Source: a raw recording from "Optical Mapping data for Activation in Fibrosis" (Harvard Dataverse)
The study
Voltage-dye optical mapping of paced atria from 7 animals (3 control, 4 with a history of persistent atrial fibrillation), each paced from four sites, collected to compare electrical activation between groups and pacing sites.

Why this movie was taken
One recording of that set, not chosen for its content. It shows the left atrial roof (epicardium) of an isolated, perfused goat heart, animal G19003, after at least 6 months of induced persistent AF; any arrhythmia was shocked away before pacing. Dye di-4-ANEPPS; blebbistatin suppresses contraction. Paced from the 'right' electrode (pulmonary-vein side; may not match the screen side): S1 train every 500-600 ms, then one premature S2. Stimulus instants are not given; the authors' window for the last S1 beat is 49-189 ms from movie start; no S2 beat is listed. Left: raw fluorescence. Right: same field, -dF/F against the first 40 ms, black -0.4% to white 4.2%, brighter = depolarised, Gaussian-smoothed, fixed contrast. Dim areas are noisy; drift and motion are uncorrected. Field 17 x 17 mm (85 µm per movie pixel, enlarged 2x). 500 frames, 1.98 ms each (six camera frames averaged), covering 4.661-5.651 s of an 8 s recording.

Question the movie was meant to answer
When, where and in what pattern does the membrane-voltage signal change across the mapped field during and after pacing?

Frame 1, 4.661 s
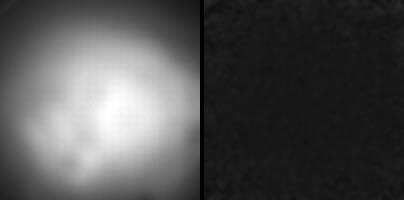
The left atrial roof is a sheet of atrial myocytes coupled end to end and, less strongly, side to side by gap junctions, with collagen and fat between bundles. A paced stimulus should open sodium channels in the myocytes near the electrode. Their inward current then depolarises coupled neighbours, so excitation spreads as a wave, calcium current briefly sustains each action potential, and potassium currents restore rest. In other work, months of AF shorten atrial action potentials and add fibrosis that separates bundles, making conduction slower and more direction-dependent. The last S1 beat tests conduction in rested tissue; a premature S2 would test it before sodium channels have fully recovered. Di-4-ANEPPS in the membranes reports voltage, and blebbistatin blocks myosin, so contraction should contribute little to the signal.

The myocytes are most likely at their resting potential, in diastole between paced beats: the voltage map is flat across the roof, with no depolarised patch or front, and the close-up shows only faint noise. Because the first 40 ms serve as the reference, this flatness shows a lack of early change rather than absolute voltage. The uneven raw fluorescence probably reflects illumination, dye loading and tissue curvature, not excitation.

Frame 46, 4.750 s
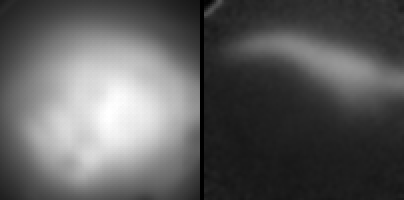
The last S1 beat has captured the roof, and excitation is now spreading through its myocytes. After about 70 ms of rest, a faint patch depolarises at about 4.732 s, with a brief, weak dip about 4 mm to one side. Paired depolarisation and hyperpolarisation is expected beside a stimulating electrode (PMC4461281), so the patch is probably the pacing site. By 4.750 s depolarisation fills an oblique band from one edge almost across the field. The wave has covered roughly 11 mm lengthwise (about 0.7 m/s) but only 2-3 mm toward the still-resting tissue below.

Such anisotropy fits sodium current passing readily along end-to-end coupled myocytes and more slowly across bundles. The band lengthens steadily from the patch, which argues against near-simultaneous breakthrough from a deeper bundle. Tissue above it brightens only weakly, through incomplete excitation, overlying fat or poor signal; these frames cannot separate them. The corner streak precedes activation and is probably drift, not an early focus.

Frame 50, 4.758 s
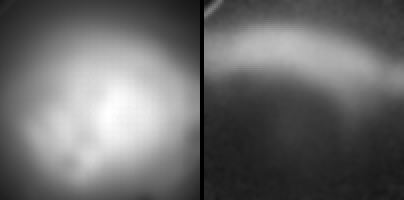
Excitation is still recruiting resting myocytes, quickly along the band and slowly across it. The band's thin end reaches the field edge by 4.754 s, covering roughly 1.5-2 mm in about 4 ms. Its lower margin advances about 1 mm near the pacing end and up to about 2.5 mm farther along over the full 8 ms (0.1-0.3 m/s), and the opposite margin moves outward by about 1.5 mm. Excitation therefore leaves the band on both sides at a fraction of its lengthwise speed, which strengthens the case for direction-dependent coupling. Fibrosis between bundles could slow the crosswise spread, but normal side-to-side coupling or an obliquely rising wave could too.

The band keeps brightening, although a single atrial myocyte's upstroke takes only a millisecond or two. Each pixel probably sums cells at several depths that fire in sequence, with smoothing adding to the blur. No tissue has begun to repolarise.

A faint, diffuse rise also builds in the resting tissue ahead of the front, across several frames. It may be depolarisation in a deeper bundle approaching the epicardium; scattered light is the alternative, and a distinct surface breakthrough is not yet visible.

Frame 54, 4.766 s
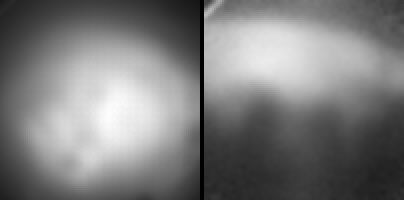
Excitation has stopped moving across the roof as one smooth margin and now enters the resting myocytes along preferred paths. The front breaks into three tongues. The middle one advances about 3 mm in 8 ms (near 0.4 m/s) and another spreads near the field edge at a similar pace, while the tissue between them lags. The third, present earlier, deepens in signal but moves only about 1 mm.

The middle tongue grows into the faint rise noted earlier, which is now a streak reaching well ahead of the front. That favours depolarisation already under way there, probably in a deeper or crossing bundle, over scattered light alone, which should fade evenly from the front. The lagging gaps could be poorly coupled or fibrotic tissue, but ordinary bundle layout would also do this, and one beat cannot separate them.

The band's core is still brightening, so more of its depth is probably being recruited. On its far side the blurred margin also keeps moving outward, near 0.2 m/s, so that tissue is being activated across the fibres rather than merely glowing. No repolarisation is visible.

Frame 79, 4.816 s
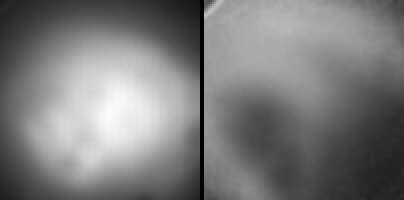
The roof's activation ends and its myocytes begin to repolarise. Between 4.766 and 4.774 s the tongue near the field edge runs about 5-6 mm into resting tissue (near 0.7 m/s), matching the fast axis and suggesting a well-coupled bundle. The band's far side, previously rising only weakly, fills by 4.782 s, so that tissue is excitable and was late.

From about 4.782 s the margins barely move. The pocket between tongues rises to about 1.4%, some 40% of the band's signal, in step with its neighbours, then fades with them, so it was not simply lagging. Much of the area beyond also answers this beat, reaching about 1-1.4% next to the tongues and only about 0.5% in the farthest corner. Those myocytes are therefore excitable at the slow pacing rate; fat, fibrosis, fewer viable cells or deep layers could thin their signal, and some of it may be scattered light.

The early band dims first, then nearly everything fades together without a clear plateau. Outward potassium current probably now exceeds the inward calcium current; reduced calcium current after long AF would fit, but drift could alter the slope and repolarisation is incomplete.

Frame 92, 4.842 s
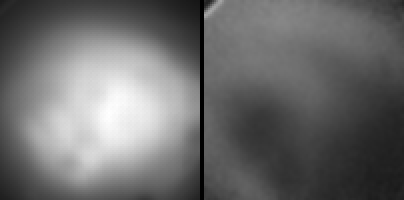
The roof's myocytes keep repolarising, almost in step and without a plateau. The depolarised tissue loses roughly a third of its remaining signal in 26 ms, fading steadily while its pattern stays in place. No margin sweeps back across the roof, and the late-activated tongue near the field edge fades about as fast as the rest. Each myocyte repolarises through its own potassium channels, and current through gap junctions probably evens out differences between neighbours. Inward-rectifier current likely contributes more as voltage falls; in other work long AF increases it, shortening action potentials.

About 90 ms after the band fired, repolarisation is well advanced but incomplete, so many sodium channels are probably still inactivated.

The dim pocket and the weakly responding area beyond lose the same fraction, from about 1.0% to 0.6%. They are thus repolarising on the same schedule, which suits a diluted or scattered signal from excited tissue better than block or an independent late response.

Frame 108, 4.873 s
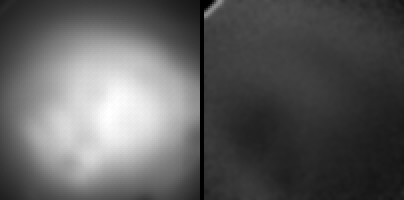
The roof's myocytes have moved into late repolarisation, about 120 ms after the band fired. The depolarised tissue loses roughly half of its remaining signal in 31 ms, at a fairly even pace and with no new front or second upstroke. Potassium efflux, increasingly through inward-rectifier channels, is probably bringing the membranes close to rest. Sodium channels recover as voltage falls, so excitability should be returning, though no stimulus tests it here.

The late-activated tongue near the field edge fired some 20 ms after the band, yet relative to its own peak it recovers only about 10 ms later, half-recovering in about 70 ms against 80 ms. Its action potentials are therefore probably shorter. Current through gap junctions can do this by pulling late-firing cells toward already repolarising neighbours, though intrinsic differences in potassium current or drift in the signal are alternatives.

The dim pocket and the area beyond also lose more than half of what signal they had, still in step with their surroundings, supporting diluted or scattered signal from tissue that did fire. A small residual signal persists elsewhere, from unfinished repolarisation or baseline drift.

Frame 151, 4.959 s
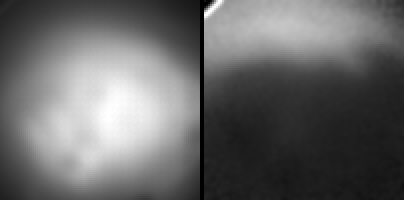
The myocytes finish repolarising, a premature stimulus finds them barely recovered, and a new wave then excites the roof roughly 200 ms after the last S1 activation began. At 4.879-4.885 s, about 149 ms after the S1 stimulus, a patch some 3 mm wide at the S1 pacing site rises slightly, with a dip beside it, then fades. This is probably S2: the paired polarisation repeats S1's, and its hyperpolarised side may be more apparent in refractory tissue (PMC4461281). No front leaves the patch across the mapped surface, so local sodium channels were probably still too inactivated, although deep or unmapped capture remains possible.

Residual signal is near baseline by 4.901-4.915 s. Depolarisation then enters along the edge beyond the S1 band at about 4.926-4.931 s, and over 4.945-4.959 s its broad, curved front advances about 4 mm (near 0.3 m/s), with a small lobe leading. The entry tissue conducts again some 175-180 ms after S1, consistent with short refractoriness after long AF. The wave could be S2 excitation arriving by a long route, which would fit local block, or an ectopic or re-entrant beat.

A faint streak rises ahead of the front from about 4.94 s, where S1's streak appeared, probably in a deeper bundle.

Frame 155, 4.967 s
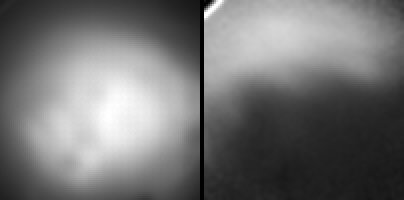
The second beat keeps recruiting repolarised myocytes, but its smooth, curved front now breaks into lobes. Along the field edge it runs about 5 mm in 8 ms (near 0.6 m/s), while the middle of the front advances only about 1.5-2 mm (near 0.2 m/s) and grows a small tongue by 4.967 s. The lobe already leading on the opposite side gains 1-1.5 mm, and the notch beside it partly fills, so that tissue was late rather than unexcitable.

A lobed front also formed on the S1 beat, including a fast tongue near an edge. If these tongues overlie one another, fixed bundle structure or scar probably steers both waves, more likely than chance patchiness in sodium-channel recovery. Incomplete recovery could still slow the middle of the front, but so could conduction across fibres or a change in front angle.

Myocytes behind the front still brighten, probably as deeper layers join, and none visibly repolarises. Apart from the faint streak, tissue farther ahead stays at rest.

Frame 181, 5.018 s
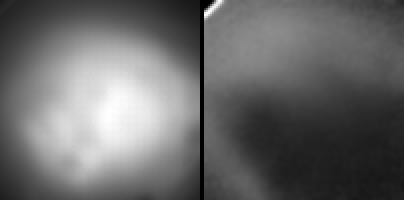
The second wave finishes recruiting the responsive tissue, then its myocytes start repolarising. By 4.974 s the leading lobe has run about 5-6 mm along the field edge (near 0.7 m/s), while the middle tongue gained only 1.5-2 mm. The lobe is as fast as the S1 edge tongue, so incomplete sodium-channel recovery does not visibly slow this path, probably a well-coupled bundle.

After 4.984 s the margins barely move, and the deep notch between lobe and tongue persists. The area beyond answers far less than on S1: about 37 square millimetres that reached 1% or more now keep only about a quarter of that signal, while the main band keeps four fifths. It includes some of the brightest raw fluorescence, so lack of light is not the reason. Fat or scar alone would weaken both beats alike, so much of this tissue was probably blocked or only weakly excited at the short interval, perhaps where poor coupling adds to incomplete sodium-channel recovery.

From 4.984 s the excited tissue loses about 40% of its signal by 5.018 s, almost together and without a plateau, as on S1. Potassium current probably again outweighs calcium current, with gap junctions evening out differences.

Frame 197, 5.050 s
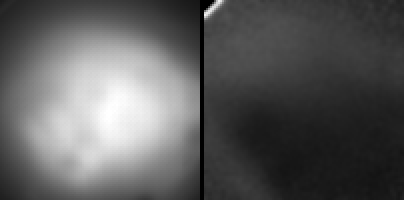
The myocytes carry the second beat through late repolarisation, roughly 105-120 ms after its front entered. The excited tissue loses about half of its remaining signal in 32 ms, steadily and with its pattern in place, so each region is probably repolarising through its own potassium current, evened out by gap junctions. The lobe along the field edge fired last and fades in proportion to the rest: it half-recovers in about 57 ms, close to the band's 59 ms. Unlike on S1, its action potentials are not clearly shorter than those of the earlier band.

This halving comes perhaps 15-25 ms sooner after activation than the comparable S1 phase. That would fit a shorter action potential after a short diastolic interval, when calcium current has only partly recovered, but uncertain local timing and drift could produce the same difference.

No new front appears while excitability is probably returning. The notch and the area beyond lose what little signal they gained and are close to baseline.

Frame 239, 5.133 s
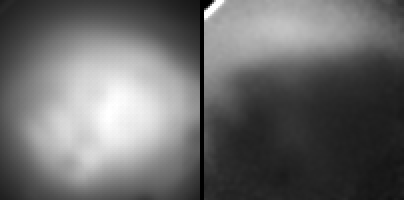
The roof's myocytes finish repolarising, then a third wave excites them roughly 160 ms after the previous one entered. Before its front is clear, a streak in the poorly responding area depolarises: it appears at about 5.077 s, spreads outward and reaches about 0.5% by 5.100 s, with quiet tissue between it and the entry edge. It lies where the S1 streak ran ahead of the front. A local onset in resting tissue favours weak or deep excitation, probably of the same bundle, over drift or light scattered from the edge.

Depolarisation enters along the far side of the S1 band by 5.085-5.092 s. No stimulus mark precedes it, so this wave is probably unpaced. Re-entry from outside the field now seems likely; ectopic firing remains possible, and no circuit is visible.

The front first nearly stalls (about 0.06 m/s at 5.102-5.116 s), then its middle gains about 3 mm in the last 14 ms (near 0.2 m/s), while one flank hardly advances. Incomplete sodium-channel recovery probably contributes. The lobe along the other flank gains about 5 mm (near 0.35 m/s), repeating the favoured path and supporting fixed bundle structure.

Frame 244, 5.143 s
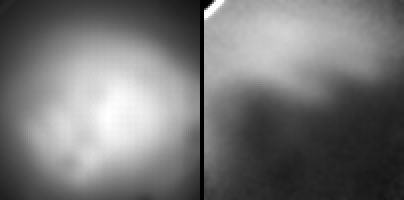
The third wave now enters the resting myocytes through tongues, much as the second did. A middle tongue sprouts from the nearly smooth front by 5.135 s and runs obliquely about 3 mm in 8 ms (roughly 0.4 m/s), twice the pace of the front's middle just before. The previously stalled flank also advances about 2 mm and forms its own lobe, with a lagging, only partly excited notch between them.

This speed-up argues against incomplete sodium-channel recovery as the whole explanation for the earlier slowness. The wave has probably turned from crossing bundles to running along one, although continued recovery or near-simultaneous breakthrough from deeper layers could look similar. Tongues and notches on successive beats favour fixed bundle or scar structure.

Along the opposite field edge the leading lobe runs about 5 mm in 10 ms (0.5-0.6 m/s), still faint at its tip, so the favoured path again conducts fastest. The streak ahead, which flared before the front arrived, is still slightly raised but shows no new upstroke. Excited tissue still brightens, without visible repolarisation or a visible circuit, leaving re-entry unproven.

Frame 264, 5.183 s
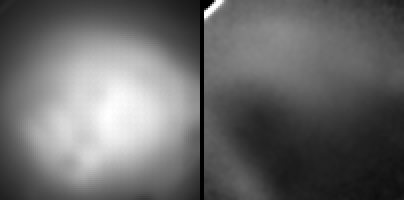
The third wave finishes recruiting the responsive tissue, and its myocytes then repolarise. Between 5.143 and 5.151 s the leading lobe runs its last 4-5 mm along the field edge as a narrow strip (roughly 0.6 m/s). This path was about as fast on the second beat, so it has recovered enough sodium current even at this short interval, which supports a well-coupled bundle there.

By 5.157 s the middle tongue has broadened and the notch beside it has partly filled, so that tissue was late rather than unexcitable. The margins then hold. The pocket and the area beyond stay dim: tissue that gave 1% or more on S1 reaches only about 30% of that on this beat, while the main band keeps about 70%. Block or weak excitation at the short interval therefore probably still adds to any fixed effect of fat or scar.

From 5.149 s the first-excited tissue loses perhaps 40% of its signal by 5.183 s, without a plateau, much as on the second beat. The strip peaks slightly later, then fades too. No re-entrant front appears; waves entering twice from the same side fit either a circuit outside the field or a repetitive focus.

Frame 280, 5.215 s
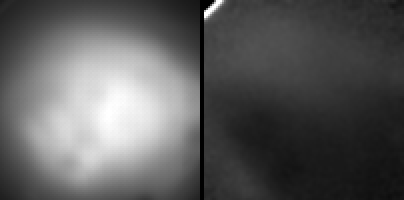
The myocytes carry the third beat through late repolarisation, about 90-125 ms after its front entered. The main excited region loses roughly half of its remaining signal in 32 ms, steadily and without a second upstroke, as potassium efflux, probably increasingly through inward-rectifier channels, draws the membranes toward rest.

The late strip along the field edge loses slightly more than half, so the last myocytes to fire again show no prolonged recovery. Gap-junction current from repolarising neighbours, or shorter intrinsic action potentials, could explain this for a third beat.

The timing closely matches the second beat at the same stage, so the roughly 160 ms interval brings no clear further shortening, though drift limits that comparison.

No new front appears, but this does not yet argue against re-entry or a repetitive focus: at the last interval, the next wave would enter only near 5.25 s. Sodium channels are probably recovering meanwhile, leaving the tissue increasingly excitable.

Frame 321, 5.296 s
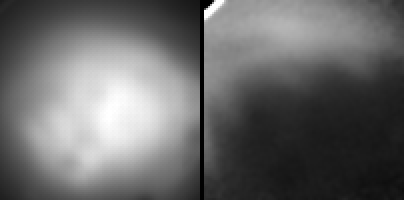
The roof's myocytes finish repolarising and, after only a brief rest, are excited by a fourth wave. The residual signal fades through 5.228 s. Depolarisation is just detectable along the same edge at 5.242 s, about 152 ms after the third entry and slightly sooner than the previous 159 ms. Two similar cycles make a sustained rhythm likely, either re-entry outside the field or rapid focal firing; the shared entry side cannot separate them. The streak that flared before the third wave rises only barely this time, near 5.247 s.

The front barely moves at first (about 0.05 m/s), then its middle gains 1.5 mm and next 3 mm in successive 14 ms steps (0.1-0.2 m/s). Myocytes probably conduct slowly across fibres here, with sodium channels still incompletely recovered. The opposite-flank margin again nearly stalls before a tongue sprouts beside it by 5.296 s. Along the favoured field edge, the lobe and the weaker strip ahead of it together run about 6-8 mm in the last 14 ms (near 0.5 m/s). This repeated pattern further supports fixed bundle or scar structure. Behind the front, tissue still brightens; repolarisation is not yet evident.

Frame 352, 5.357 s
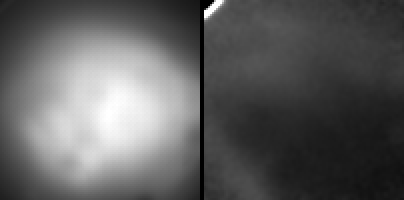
The fourth wave finishes recruiting the responsive tissue, then its myocytes repolarise to somewhat over a third of peak signal. By 5.306 s the middle tongue has run obliquely about 2-2.5 mm (near 0.25 m/s), and between 5.306 and 5.316 s the strip along the opposite field edge reaches the end of the field. The strip again fires about 160 ms after its previous activation, so this path still follows every cycle, probably because well-coupled bundles conduct even with partly recovered sodium channels. The notch and the area beyond stay dark, and tissue that reached 1% or more on S1 now shows barely an eighth of that, while the main band keeps half. This weakening supports rate-dependent failure there.

The first-excited tissue fades from about 5.306 s without a plateau. The strip peaks 10-20 ms later and stays behind: at 5.357 s its far end still holds over half of its peak, while the band is at about a third. Its last cells thus recover late on this beat, so the shorter action potentials seen there on S1 are not a fixed property of this path.

No fifth front is visible. At the previous interval it would enter near 5.39-5.40 s, so its absence does not yet show that the rhythm has stopped.

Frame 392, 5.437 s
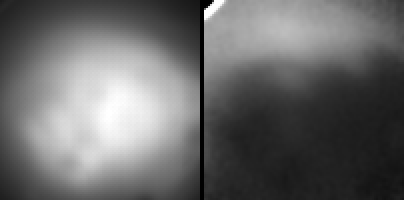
The myocytes finish repolarising and a fifth wave excites them from the same side, so the rhythm is sustained. The residual signal fades close to baseline by 5.383 s, and the front is clear by 5.397 s, about 147 ms after the fourth entry. Intervals of 159, 152 and now 147 ms (about 400 per minute) suggest an organised, slightly quickening tachycardia at this surface rather than fibrillation. A re-entrant circuit or a regular focus beyond the field could drive it.

As on the third beat, the streak in the poorly responding area depolarises locally, from about 5.374 s to a weak peak near 5.39 s, as the new wave first touches the edge. It is probably the same deep or crossing bundle, which therefore still fires on some cycles, though motion could add to so small a rise.

The middle of the front creeps at roughly 0.1 m/s, probably across fibres with sodium channels only partly recovered. Between 5.423 and 5.437 s a middle tongue gains about 4 mm (near 0.3 m/s) and the lobe along the favoured edge about 6 mm (near 0.4 m/s), while the far end of the opposite flank nearly stalls. A smooth front breaking up in familiar places again fits fixed bundles or scar. Excited tissue still brightens.

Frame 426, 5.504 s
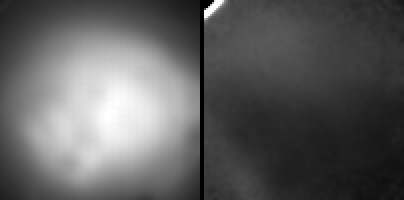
The fifth wave finishes recruiting the responsive myocytes, which then repolarise to about a third of peak signal without a plateau. Between 5.437 and 5.449 s the middle tongue gains about 3 mm obliquely (near 0.27 m/s). By 5.459 s the opposite flank has filled and the narrow strip has reached the end of the field, its last 5 mm taking about 10-12 ms (0.4-0.5 m/s). The favoured bundles therefore still conduct on every cycle.

The strip fires about 151 ms after its previous run, against 158 ms before, matching the gradual shortening at the entry edge. A shortening re-entrant path, a quickening focus or action potentials that shorten with rate could cause it.

The flank with the late-filling tongue fires 5-10 ms after the first-excited middle yet half-recovers at about the same time, consistent with slightly shorter action potentials there, helped by gap-junction current. The strip, which fires last, recovers last. The pocket and area beyond stay dark. No sixth front is visible, but at this interval it would enter only near 5.54 s.

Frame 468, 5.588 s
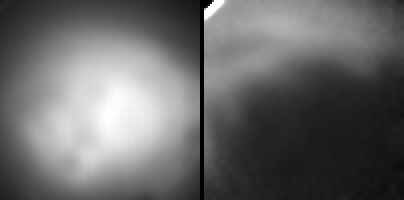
The myocytes finish repolarising from the fifth beat, and a sixth wave excites them from the same side almost at once. Residual signal is still fading at 5.532 s as the first faint rise appears along the entry edge, and a clear front is present by 5.546 s. That is about 142 ms after the fifth entry, following 159, 152 and 147 ms, so the tachycardia persists and keeps quickening slightly. A circuit or a focus outside the field remains equally possible.

The middle of the front at first nearly stalls (about 0.04 m/s), then speeds up to about 0.2 m/s, probably crossing fibres as sodium channels recover. One flank's far end nearly stalls while a short tongue sprouts beside it; along the favoured edge, the lobe and a weaker strip ahead run about 6-8 mm in the last 14 ms (near 0.5 m/s). This repetition again favours fixed bundles or scar.

A slightly dimmer streak lies just behind that lobe's leading margin. Less recovered myocytes firing weaker action potentials could explain it, as could uneven depth recruitment. The area beyond remains dark, and this time its streak does not flare before the wave, so that bundle does not follow every cycle.

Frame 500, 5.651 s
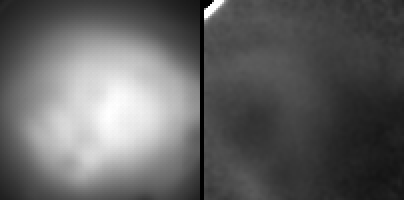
The sixth wave finishes recruiting the responsive myocytes, and the main band then repolarises to somewhat under half of its peak without a plateau. The middle tongue runs obliquely about 4-4.5 mm between 5.588 and 5.609 s (about 0.2 m/s). The strip along the favoured edge reaches the field end by 5.609 s, about 140 ms after its previous run, so the tachycardia is still quickening slightly.

From about 5.621 s, as nearly everything else fades, a weak wave enters the poorly responding area from the field edge beside the strip's end. It moves back toward the middle tongue, covering about 5-6 mm in 10-15 ms (near 0.4-0.5 m/s) and raising the signal by about 0.4%, while the strip's end stops fading. An ordered, moving onset favours excitation of deeper or sparse myocytes over drift or motion. It follows the strip by about 20 ms, so the wave may have turned at or beyond the field edge and returned through tissue that missed the first pass. Such a returning path could help sustain re-entry.

No complete circuit is visible, so re-entry and a focus outside the field remain open. The recording stops before a seventh wave would enter, near 5.68 s, so it shows no termination.

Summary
The left atrial roof is a sheet of myocytes coupled by gap junctions. Sodium current carries excitation from cell to cell, and potassium current then restores rest. After about 70 ms at rest, the last S1 beat starts at about 4.732 s, spreads as an oblique band, then branches into tongues until about 4.782 s. The myocytes repolarise nearly together, without a clear plateau, and approach baseline by 4.901-4.915 s.

At about 4.881 s, 149 ms after the S1 stimulus, the same site depolarises briefly with a dip beside it. This is probably S2, and no front leaves it across the surface. A second wave enters from another side at 4.926-4.931 s, and four more follow from that side, at intervals of about 159, 152, 147 and 142 ms. They form an organised, slightly quickening tachycardia, driven by re-entry or a focus outside the field.

From the third wave on, the front nearly stalls at first; each of the five waves crosses the middle at about 0.1-0.3 m/s, then breaks into tongues and runs faster along one field edge (about 0.4-0.7 m/s). The last cells to fire have shorter action potentials on S1 but not consistently later. The sixth beat is repolarising when the movie ends at 5.651 s.

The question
Largely answered for timing and surface pattern: rest at 4.661 s, S1 activation at 4.732-4.782 s, recovery through 4.842-4.915 s, a probable S2 mark at 4.881 s, then five waves from one side. The frame at 5.296 s shows their typical lobed front.

Their source is not shown. Whether S2 captured deep or unmapped tissue is unknown, and no complete circuit or focus lies in view. Depth is blended within each pixel, so the speeds are apparent ones. Drift limits repolarisation timing, and one recording cannot compare groups or pacing sites.

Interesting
1. The probable S2 fails to spread locally, yet a wave arrives from another side about 45-50 ms later and rapid waves follow. Block near the electrode with conduction by a longer route would explain this and could start re-entry; a coincident focus is the alternative. The tachycardia is fairly certain, its mechanism is not. Stimulus markers, the rest of the recording and wider mapping could separate these.

2. Fronts break up in similar places, with one fast edge path. Bundles or scar probably steer them (moderately sure). Pacing from the other sites, then aligning the maps with fibre and collagen histology, would test this.

3. About 37 square millimetres that responded clearly on S1 keep only a quarter of that signal on the second beat and about an eighth on the last three, while the main band keeps about 80% and then half. Rate-dependent block or weak excitation is therefore likely there. In one control recording of the set, a premature beat about 200 ms after S1 still excited nearly the whole field, although the longer interval limits that comparison. Stepwise S1-S2 intervals with local electrograms would test it.

4. Inside that area a streak fires weakly on its own schedule, at about 5.08 and 5.38 s, and from 5.621 s a weak wave runs back through it toward the middle tongue. It may be a deep or returning path of a circuit (tentative, because the signals are small and motion was not corrected). Endocardial mapping at the same time would show it.

